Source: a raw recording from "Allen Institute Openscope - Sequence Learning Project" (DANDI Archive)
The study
Head-fixed mice passively watch three 2 s natural movie clips (A, B, C) while four visual cortical areas are imaged at two depths each. Random-order sessions come before and after training on a fixed A-B-C sequence, to ask whether neurons come to predict it and whether several areas share this.

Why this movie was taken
It samples a random-order session after two recorded training sessions, 27 min in. Awake female mouse 677038, 106 days old, Cux2-CreERT2;Camk2a-tTA;Ai93(TITL-GCaMP6f); two-photon, lateromedial area (LM), 263 µm deep. GCaMP6f in upper-layer excitatory neurons brightens when a cell fires. Left: fluorescence. Right: dF/F against each pixel's clip median, black 0% to white +25%, more smoothed. Flickering speckle is noise. 142 frames, about 0.42 s apart, each averaging 4 raw frames, so fast changes blur; 1.21 µm per pixel; motion-corrected; no bleaching correction. Onsets (s): A 0.8, 2.8, 4.8, 12.8, 24.8, 32.9, 34.9, 46.9, 58.9; B 6.8, 10.8, 14.8, 16.8, 20.8, 36.9, 40.9, 42.9; C 8.8, 26.9, 30.9, 44.9, 48.9, 52.9, 54.9, 56.9; grey -1.2, 18.8, 22.8, 28.9, 38.9, 50.9. Mean running speed reads 0 cm/s throughout.

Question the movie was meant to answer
Which cells, if any, change brightness, when, and does this bear any relation to the clips or grey screen?

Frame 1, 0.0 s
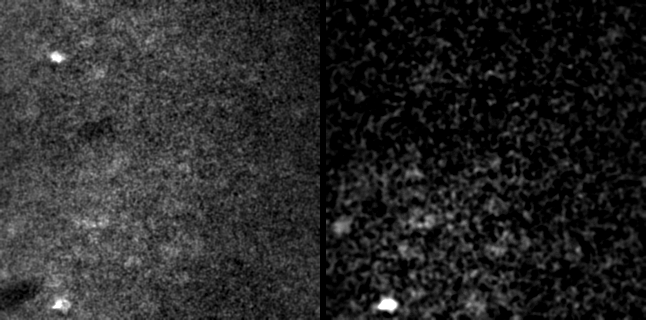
Excitatory neurons of the upper layers in mouse area LM, a higher visual area, are being watched through GCaMP6f. When one of them spikes, calcium enters through voltage-gated channels, binds the sensor and brightens the soma, then is cleared over several hundred milliseconds. Each LM cell combines input from primary visual cortex with feedback and local inhibition, and in other recordings upper-layer cells fire sparsely. The test here is whether any cell follows clips A, B or C or the grey screen in a random-order session, after the mouse has trained on the fixed sequence.

The network is now mostly quiet: the screen has been grey for 1.2 s and clip A is 0.8 s away. One soma-sized source near a dark, probably vascular, gap is bright and well above its own median, so that cell is probably carrying high calcium without a clip on screen. Spontaneous firing or a decaying response to earlier input could both explain it. A second bright source, far from it, shows no dF/F rise, so it sits near its usual level; it may be a persistently calcium-loaded or strongly expressing cell. Diffuse, weak elevation around the active cell's half of the field suggests mild neuropil activity, though noise and slight focus changes could contribute.

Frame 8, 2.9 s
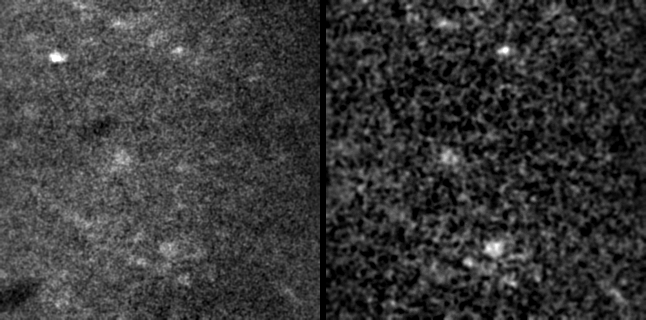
The excitatory population moves from one dominant active cell to several weaker ones. The neuron beside the dark gap dims sharply by 0.8 s and is near baseline by 1.7 s. It was therefore clearing calcium before clip A could have affected it, which supports spontaneous firing or an earlier input over a response to A. During most of the first A, LM is sparse: only small, brief sources rise, at 1.3 s, 1.7 s and 2.1 s, and in different places.

At 2.9 s, about when A starts again, a small bright source, two broader soma-sized patches and a faint oblique process, probably a dendrite or axon, brighten together over a raised background. The small source lies where the 1.3 s flash was, about 0.5 s into the first A, so the same neuron has probably been active early in both As, weakly at first. It had not been active in the preceding grey. Shared input at the clip transition could drive all these sources, but the time averaging leaves room for late clip A activity, and a brightness or focus shift could add to the background. Two early-A events make a response to A possible, not proven. The persistently bright cell barely changes.

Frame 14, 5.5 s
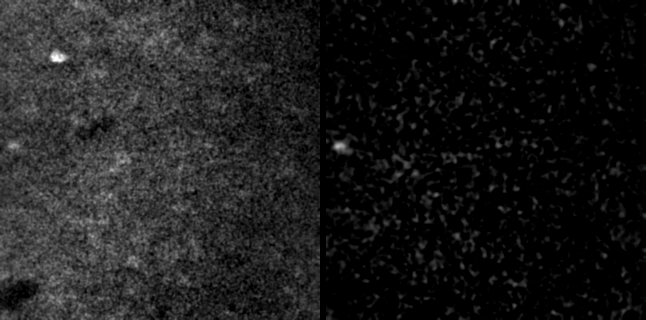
The excitatory network stays sparse, with activity passing between single cells. The small source that rose at 2.9 s is still climbing at 3.4 s, where its GCaMP6f signal is about 30% above baseline, fades by 3.8 s and is nearly gone by 4.2 s. That rise and slower clearance fits a spike burst early in the second A. Because the same site flashed weakly 0.5 s into the first A, drive by early A is now a reasonable suggestion for this neuron. It barely lifts at 5.0 s, early in the third A, so any response varies greatly. The two broader patches, the oblique process and the raised background collapse by 3.4 s, so they probably do not share its drive.

Just after the third A begins, at 5.0 s, the broader patch below the dark gap brightens again, and the background rises for one frame. This cell may respond to the clip transition or the start of A, although the first A showed no clear response. The gap also looks less dark at both moments, so a brief focus shift or stray light could contribute. By 5.5 s this cell is near baseline, and a different source at the tissue edge is active, about 0.7 s into A. It gave no clear response in the second A, so selectivity is unproven.

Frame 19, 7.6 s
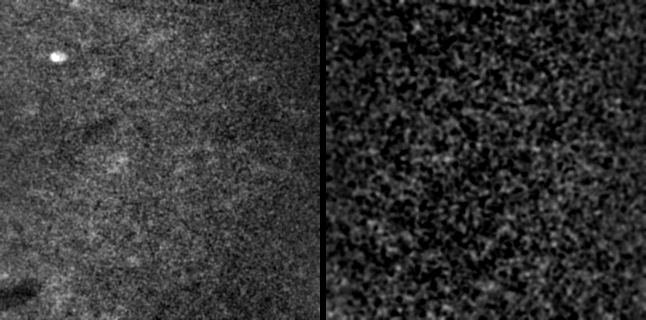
A few excitatory neurons probably fire briefly just after clip A gives way to B. The tissue-edge source is back at baseline by 5.9 s, and LM is nearly silent late in A, at 6.7 s. At 7.1 s, about 0.3 s into B, the patch below the dark gap brightens with a neighbouring patch, as does a source beside the lower dark gap. All three have largely faded by 7.6 s, consistent with a short spike burst and calcium clearance.

The patch below the gap has now risen near three clip changes, into A, A and B, so it is more likely to follow transitions or a shared onset feature than A itself. It showed no clear response to the first A after grey.

The background also rises at 7.1 s and stays high at 7.6 s, even within the dark gaps, which suggests screen light or a focus shift more than neuropil firing. The patches fade while it persists, so uniform light alone cannot explain them, although tissue movement still could.

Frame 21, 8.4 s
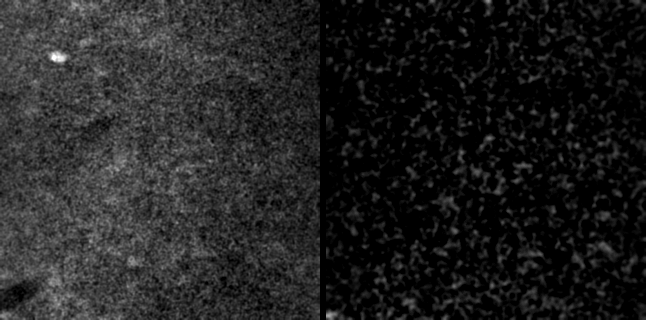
Late in clip B, the imaged excitatory neurons are nearly silent. None of the three sources that rose just after B began fires again: the patch below the dark gap stays near baseline at 8.0 and 8.4 s, 1.2 to 1.6 s into the clip. Its activity was therefore confined to the start of B, as expected if the transition or an early feature drove it, though one B presentation cannot separate these from chance firing. The only candidate rise at 8.4 s is a small spot at the tissue edge beyond the lower gap, seen once and possibly a motion-correction edge effect.

The raised background persists at 8.0 s, then drops across the whole field by 8.4 s, and both gaps darken with it. Because the gaps contain little sensor, this favours stray light from the screen, probably following the clip's brightness, over a collapse of neuropil firing. The persistently bright cell holds its level, so it gives no sign of responding to B.

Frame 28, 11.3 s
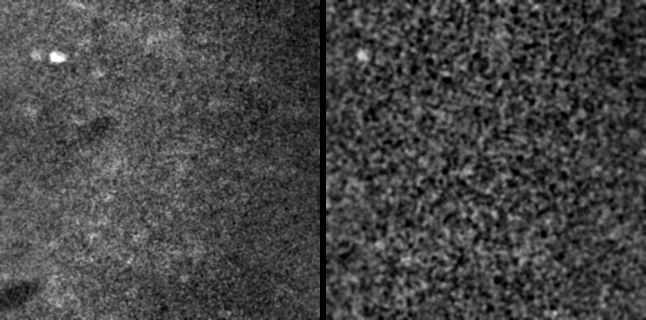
One excitatory neuron beside the persistently bright cell probably becomes active around the change from clip C to clip B. Its dF/F rises weakly at 10.9 s, about as B starts, and forms a compact soma-sized peak at 11.3 s. A faint source is already there at 10.5 s, so late-C drive or chance firing remains possible. Calcium building over successive frames fits a spike burst. No such peak was noted in the first B, so a B response is unproven.

During C the rest of the population is nearly silent. The patch below the dark gap shows no distinct rise at the start of C or B, which weakens my earlier suggestion that it follows transitions generally.

The background rises mildly at 9.2 s, falls to a low at 10.5 s and jumps field-wide at 11.3 s, lightening the gaps. Both B clips have now raised it within about 0.5 s, which supports screen light tied to clip content, though widespread neuropil activity could add to it.

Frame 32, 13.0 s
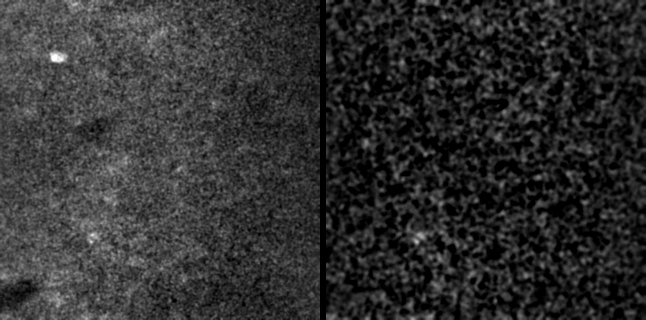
Activity passes through single excitatory neurons during the second clip B, with no sign of a shared population response. The neuron beside the persistently bright cell is back at baseline by 11.8 s. Clearance within about one frame suggests only a few spikes near B's start, so my earlier "burst" was probably too strong. A different soma-sized source, far from that cell, appears only at 12.2 s, 1.4 s into B, and could be a brief late-B response or spontaneous firing.

Tissue beside the lower dark gap brightens at 12.6 s even as the rest of the field dims, so added screen light cannot explain it. The edge spot beyond that gap is also up from 11.8 to 12.6 s, and it appeared late in the first B. That makes a late-B response possible, though an edge artefact remains likely.

The whole-field low at 12.6 s roughly matches the drop late in the first B, which supports clip-linked stray light over neuropil silencing. At 13.0 s, about 0.2 s into A, a small source between the gaps rises; one frame cannot tie it to A.

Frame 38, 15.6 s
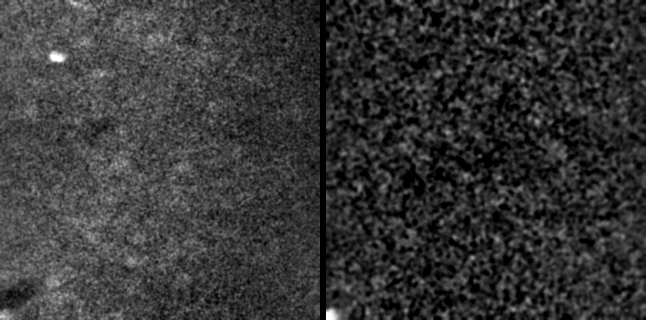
One excitatory neuron between the two gaps fires early in clip A. Its GCaMP6f signal, just rising at 13.0 s, peaks at 13.4 s, about 0.6 s into A, with a weaker adjoining patch that may be a neighbour or its own process. It is mostly cleared by 13.9 s, consistent with a brief spike burst. The timing resembles the small source in the second A, but this is a different cell, well away from it, and that earlier cell stays at baseline throughout this A. Early A therefore does not reliably drive either neuron.

The patch below the dark gap also rises weakly at 13.4 s while the background falls, so added light cannot explain it. Activity then passes to a small source beside that gap at 14.3 s, late in A. At 15.1 s the neuron that fired early in the second A flickers up again, weakly and for one frame. It does so 0.3 s into B, which counts against strict selectivity for A; a clip onset or chance firing could explain it.

The edge spot brightens at 14.3 s, during A, and again at 15.6 s, which weakens my late-B suggestion and favours an artefact. The background is lowest at 14.3 to 14.7 s, then climbs field-wide during this third B, again lightening the gaps, as stray screen light would.

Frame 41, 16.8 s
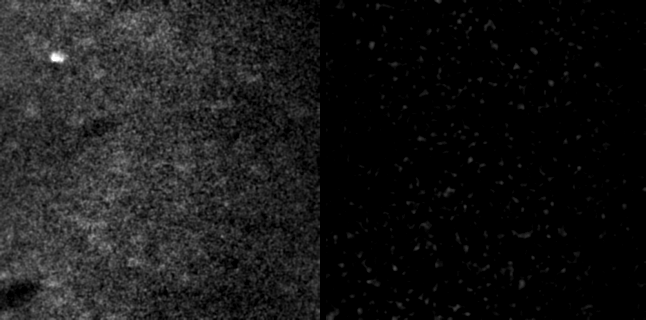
The excitatory neurons stay nearly silent through the second half of this third clip B. No soma-sized source builds over successive frames, and the patch below the dark gap and the neuron beside the persistently bright cell both stay near baseline. A faint soma-sized rise at 15.6 s, in the half of the field away from that bright cell, is gone by 16.0 s and is too weak to count as a response.

The main change is field-wide: the background eases slightly from 15.6 to 16.4 s, then collapses at 16.8 s, as B ends, and the gaps darken with it. All three B clips have now raised it and then lost it late. That favours stray screen light tied to clip content over coordinated neuropil firing, although the fall came by 1.6 s in the first B and later here.

The edge spot fades over about three frames, faster than the background at first. Calcium clearance could produce this, but an edge artefact remains likelier.

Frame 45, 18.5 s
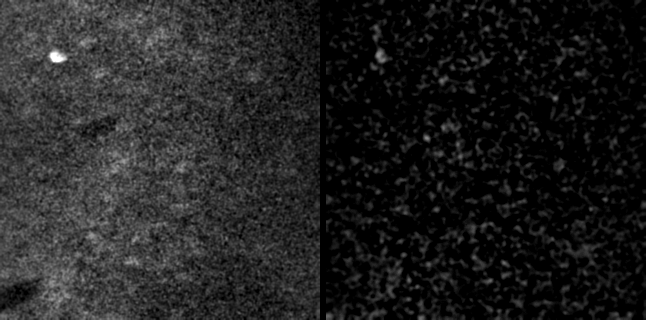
The persistently bright neuron probably adds calcium late in this fourth B. Its dF/F rises with a diffuse surround at 18.1 s and stays as a compact spot at 18.5 s, 1.7 s into the clip, while the background falls. Added light cannot explain that, though a slight shift of so bright a soma could mimic it. Nothing comparable was noted late in earlier Bs, so a B response is unproven. Elsewhere, only faint single-frame spots appear, including one at 17.7 s, and none builds like a calcium transient.

The whole field brightens by 17.2 s, peaks at 17.7 s and falls by 18.5 s, while B is still playing. Its reset and return across back-to-back Bs fits stray light tied to clip content. The lower gap seems to rise less than its surroundings at 18.1 s, so some neuropil activity may contribute. The edge spot peaks with the background, so it is still probably an artefact.

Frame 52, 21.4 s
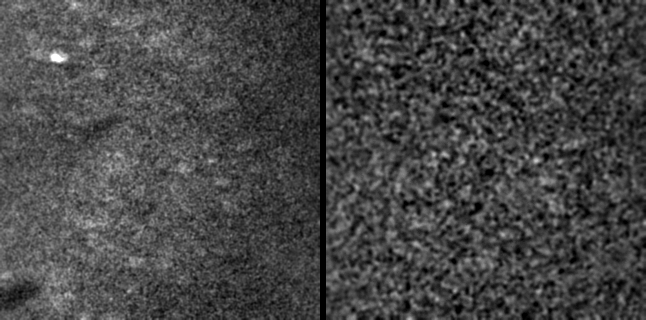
The excitatory population is close to silent through this 2 s grey period, with no sign of a grey or offset response. The persistently bright neuron still holds part of its extra signal at 18.9 s, just after B ends, and is back at its usual level by 19.3 s. Fading over about a second fits a small calcium rise late in B that then clears, and the soma did not noticeably move, so a tissue shift is less likely. One event still cannot establish a late-B response. A faint soma-sized patch far from that cell, at 20.2 s, is gone by 20.6 s and too weak to count.

B then returns, and by 21.4 s, about 0.6 s in, the whole field brightens with no group of somata standing out. All five B clips have now raised it, this time straight from grey, so no preceding clip is needed. The upper gap lightens too, again favouring stray light, but it already looked fainter at 20.6 s, so a focus shift may contribute. A small source beyond the gaps is brighter at 21.4 s; one frame cannot show whether it answers B.

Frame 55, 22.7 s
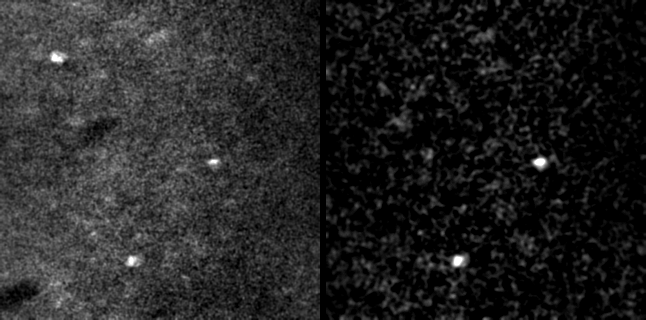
Two excitatory neurons, well apart beyond the gaps, fire strongly late in this fifth B, the clearest joint event so far. Both somata are indistinct at 21.9 s, very bright at 22.3 s, about 1.5 s into B, and smaller and dimmer but still bright by 22.7 s. That fast rise and slower fall fits a spike burst followed by calcium clearance, and added screen light could not produce such compact peaks. A weaker source beside the upper gap and another near the tissue edge also rise at 22.3 s, then fade.

Shared late-B input could recruit these cells together, though each frame's averaging hides their order and chance overlap is possible. No comparable pair was noted in the four earlier Bs, so a reliable B response is unlikely. The faint source at 21.4 s lay close to one of these somata but was gone at 21.9 s, so it was probably not the start of this transient.

The background collapses by 22.7 s, before grey begins, again matching late-B screen light.

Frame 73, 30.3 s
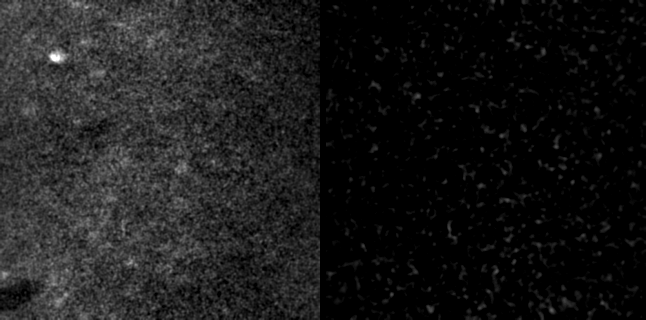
The two neurons that fired late in the fifth B clear their calcium, and only weak sources follow. Both dF/F peaks are nearly gone by 23.5 s, 0.7 s into grey, as expected for GCaMP6f after a short burst. One of the pair, the cell farther from the persistently bright neuron, may lift slightly at 26.9 s, around the change from A to C, together with a neighbouring patch. Its partner stays at baseline. The joint event is therefore unrepeated, and the faint rise does not favour any clip.

At 28.6 s, late in C, a broader patch rises where one of the two soma-sized patches stood at 2.9 s, near the start of an A. Seen once in C and once in A, it shows no preference. A faint patch at 25.2 s is too weak to call a response to A, and the persistently bright neuron holds its level. Grey again recruits no group of cells.

The background is raised for one frame in grey at 24.0 s but low at a similar point in the next grey period, at 30.3 s. A constant grey screen should give the same light, and these changes are larger in sensor-rich tissue than in dim tissue. Slow neuropil activity or focus drift probably adds them on top of any screen light. The upper gap is faint at both times, even when the field is dim at 30.3 s, which favours some tissue movement.

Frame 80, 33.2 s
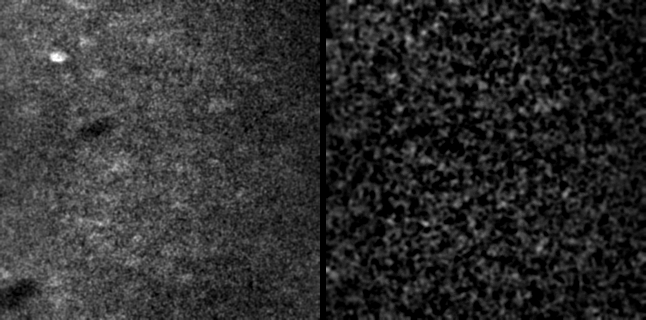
A neuron at the tissue edge beside the lower gap probably fires early in clip C. Its compact signal is faint at 31.1 s, strong at 31.5 s, 0.6 s into C, and nearly gone by 31.9 s, a rise and fall consistent with a brief spike burst. It is the source that flashed 0.3 s into the first B, so it is not selective for C. Lying so close to the edge, it could be partly affected by motion correction, but its repeated compact shape favours a cell. A patch between the gaps rises with it at 31.5 s, fades, and lifts again weakly at 32.8 s, as C ends. A smaller soma-sized source nearby is up only at 31.9 s. By 33.2 s only a thin streak remains between the gaps, perhaps a process. A faint patch far from the gaps at 33.2 s, 0.3 s into A, is unproven. The persistently bright neuron holds its level, and the population as a whole gives no shared response to C or to the change into A.

The background peaks at 31.1 to 31.5 s, just after C replaces grey, falls by 32.4 s and rises again around the change to A. At 33.2 s the upper gap is sharp and dark although the field is bright. Uniform stray light should not do this, so tissue movement or neuropil calcium probably contributes to this frame.

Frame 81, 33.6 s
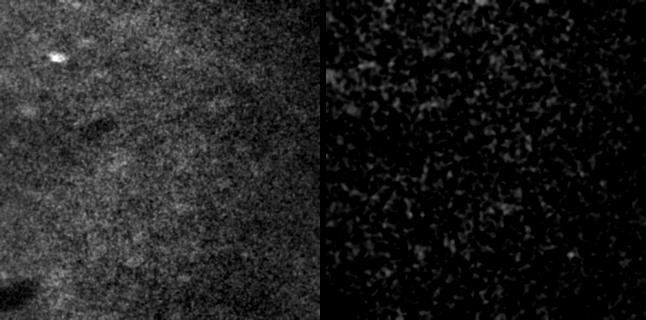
The excitatory population falls back to near silence about 0.7 s into this A, and no soma takes over. The thin streak between the gaps and the faint patch far from them, both seen at 33.2 s, are gone. Loss within one frame, along with the surrounding field, gives no sign of a burst followed by slower calcium clearance, so neither supports a response to A. Faint rises on the upper gap's tissue-edge side and one small spot far from the gaps are too weak to call firing.

The main change is a field-wide drop. The background also fell about 0.6 s into the second A and the one at 12.8 s, so it may follow A's content through stray screen light or shared neuropil drive. The drop is weaker around the persistently bright neuron, and the upper gap blurs while the lower stays dark. Uniform light alone does not explain this, so slight tissue movement or uneven neuropil activity probably contributes.

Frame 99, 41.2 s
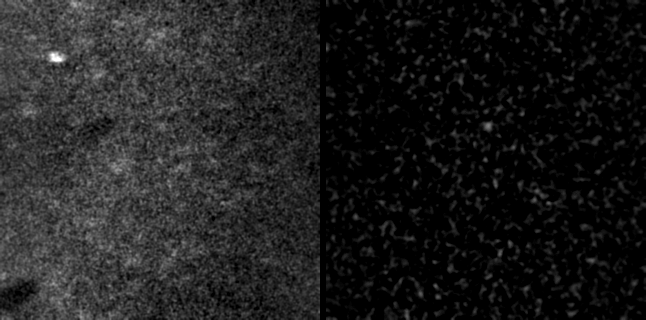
One excitatory neuron beyond the gaps fires a brief burst late in the sixth B, and it is one of the two cells that fired together late in the fifth B. Its compact soma stands out strongly at 38.7 s, 1.8 s into B, while the field is near its dimmest, so added light cannot explain it. By 39.1 s it has largely faded, as expected for calcium clearance. It peaked 1.5 s into the fifth B, so late-B drive gains some support for this cell. Its earlier partner stays silent, so the pair does not act as a fixed unit, and the first four Bs showed no comparable event. The persistently bright neuron also gains a small extra signal at 38.2 and 38.7 s, as it did late in the fourth B.

During A, a weak source far from the gaps rises at 35.7 s, and at 36.1 s several weak patches line up obliquely nearby. They could be neighbouring cells or stretches of one process.

The background jumps field-wide by 37.4 s, early in B, and collapses by 38.7 s, before grey. Six Bs now share this pattern, so clip-linked light or shared neuropil drive remains likely. At 41.2 s, 0.3 s into the seventh B, only one weak spot rises.

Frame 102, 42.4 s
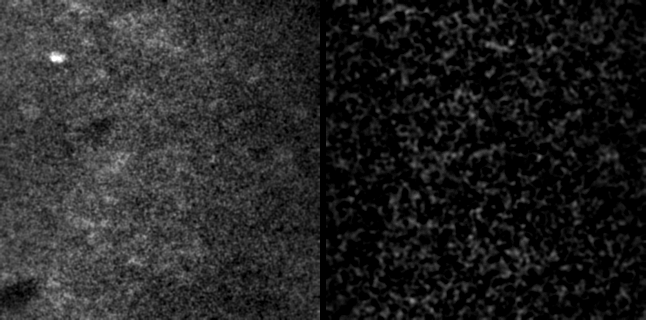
The excitatory neurons give no clear somatic response through the first 1.5 s of this seventh B. The weak spot seen at 41.2 s is gone by 41.6 s, so it was probably noise or at most a few spikes, and no other soma builds calcium over successive frames. A faint, diffuse patch far from the gaps at 42.4 s is too weak to call firing. The persistently bright neuron holds its level.

The two-cell event in the fifth B peaked at this same 1.5 s point, yet no comparable pair appears here. That weakens the late-B drive I gave slight support to, although firing in the last 0.5 s of the clip remains possible.

The background again jumps field-wide, peaking about 0.7 s into B and falling over the next two frames. This repeats the pattern of the six earlier Bs. Its near-uniform spread without bright somata favours clip-linked screen light, but shared neuropil drive could still contribute.

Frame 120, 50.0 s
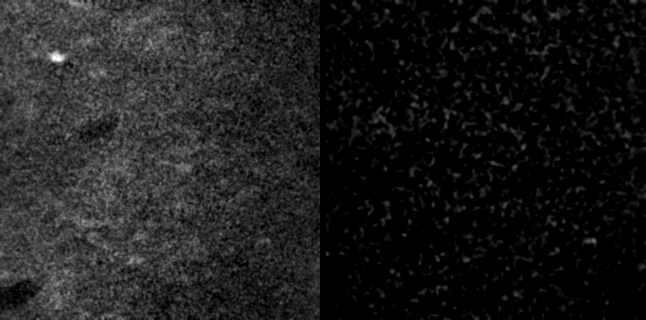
A few excitatory neurons probably fire around the change from B to C, during C and in A, without a shared response. At 45.0 s, about 0.1 s into C, three weak patches stand apart, one of them soma-sized. So soon after the change, late-B input or chance firing explains them better than C. All have faded by 46.2 s, when the neuron beside the persistently bright cell is active, 1.3 s into C, with a weaker source between the gaps. That neuron was also faintly up late in C before its 11.3 s peak, so late-C drive gains slight support over a B response. It is silent by 47.5 s and at 50.0 s, 1.1 s into the next C, so reliability is unproven.

The edge source beside the lower gap comes up again at 46.7 s, late in C, and stays up at 47.1 s, into A. It has now been active in B, in C and across this change, which fits firing unrelated to any one clip. At 47.9 s, 1.0 s into A, a source far from the gaps rises with a fainter neighbour and fades over the next frame, as calcium clearance would give. It also rose weakly 0.8 s into the previous A, so mid-A drive is possible, though most As lacked it. The 50.0 s frame holds no clear transient.

The background is high 0.8 s into the eighth B, as in earlier Bs, and very low late in A.

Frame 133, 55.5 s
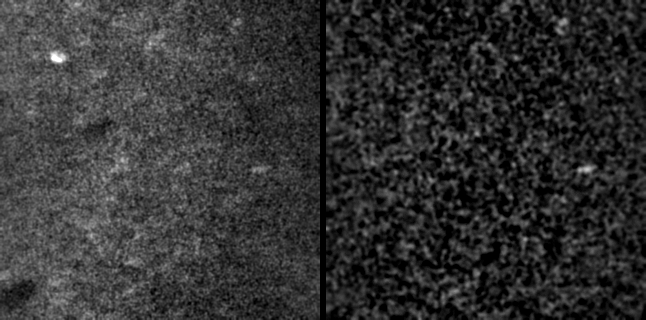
One excitatory neuron far from the gaps fires in two successive Cs, but it was already active in the grey before them. A weak source at its site rises at 52.1 s, 1.2 s into grey, beside another cell, and has faded by 53.0 s. It comes back at 53.4 s, 0.5 s into C, peaks at 53.8 s, is gone 1.7 s into that clip, and rises again 0.6 s into the next C, weaker and more elongated. It was silent 1.1 s into the previous C (50.0 s). C may drive it, but a spell of raised excitability starting in grey would explain all three events.

Earlier, at 50.9 s, two well-separated somata fire strongly just as C ends, and the persistently bright neuron also brightens. These are not the two cells that fired together at 22.3 s. Late-C drive or chance firing fits their start better than grey, because calcium needs time to build. The one near the tissue edge keeps rising to 51.3 s, 0.4 s into grey, so its firing probably outlasts the clip, whereas the other is already fading. The edge soma fires strongly again at 55.1 s, just 0.2 s into a C, and is fading by 55.5 s. Its two bursts fall at opposite ends of C, so they share no fixed point in the clip.

The background is raised at 53.8 and 55.5 s but collapses between them at 54.6 s, late in C. C-linked light or shared neuropil drive could explain this, but the upper gap's fading leaves tissue movement possible.

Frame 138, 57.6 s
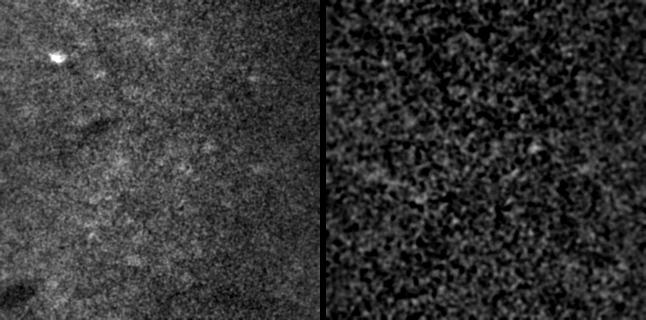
The best candidate C-responsive neuron completes a calcium transient during this C but does not clearly repeat it in the next. Its signal is compact at 55.5 s, broader and weaker at 55.9 s, faint at 56.3 s and lost by 56.7 s. That stepwise decline fits calcium clearance after a brief spike burst and makes noise unlikely. At 57.6 s, 0.7 s into the following C, only a faint, diffuse patch lies there, so drive by C remains possible but unreliable; adaptation to repeated C or chance firing could explain this.

Two other sources far from the gaps rise at 55.9 s and fade by 56.3 s, while a small one appears at 57.6 s; each stands out in one frame, too little to link to C.

The background collapses 1.8 s into C, then recovers as C restarts, matching the late fall in the preceding C. This supports clip-linked light or shared neuropil drive, although the upper gap is darker at 55.9 s while the field stays bright, so slight tissue movement probably contributes.

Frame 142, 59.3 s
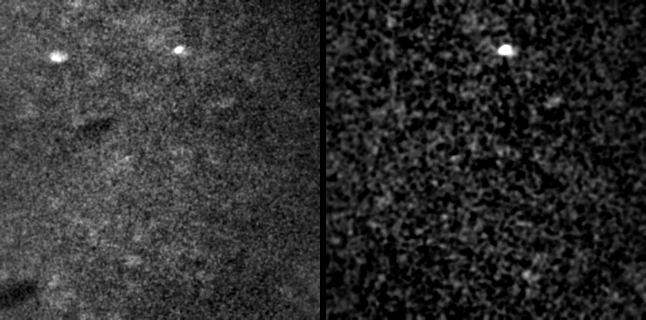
One excitatory neuron beyond the gaps, away from the persistently bright cell, fires abruptly about 0.4 s into the final A. It is the cell that burst early in the second A, and its site also rose weakly early in the first. It was at background at 58.8 s, yet by 59.3 s its compact signal is about 34% above baseline and rivals the persistently bright cell, as expected for a strong spike burst and too local for screen light. Three of nine As, all within the first 0.6 s, have now coincided with its clear activity, with no clear event in C or grey and one weak one early in B. That makes it the best candidate for an A response. It missed five As outright and barely rose in the third A, so the drive is unreliable at best and chance remains possible. Its decay is not yet seen.

The faint patch at the C candidate's site outlasts my last note: it holds through 58.0 and 58.4 s, 1.5 s into C, while the background falls around it, and is gone by 58.8 s. That suggests a weak repeat in this C, so I was too quick to discount it, though the signal is near noise.

The background again falls late in C and returns around A's onset, least deeply near the persistently bright cell, so uniform screen light may not explain it alone.

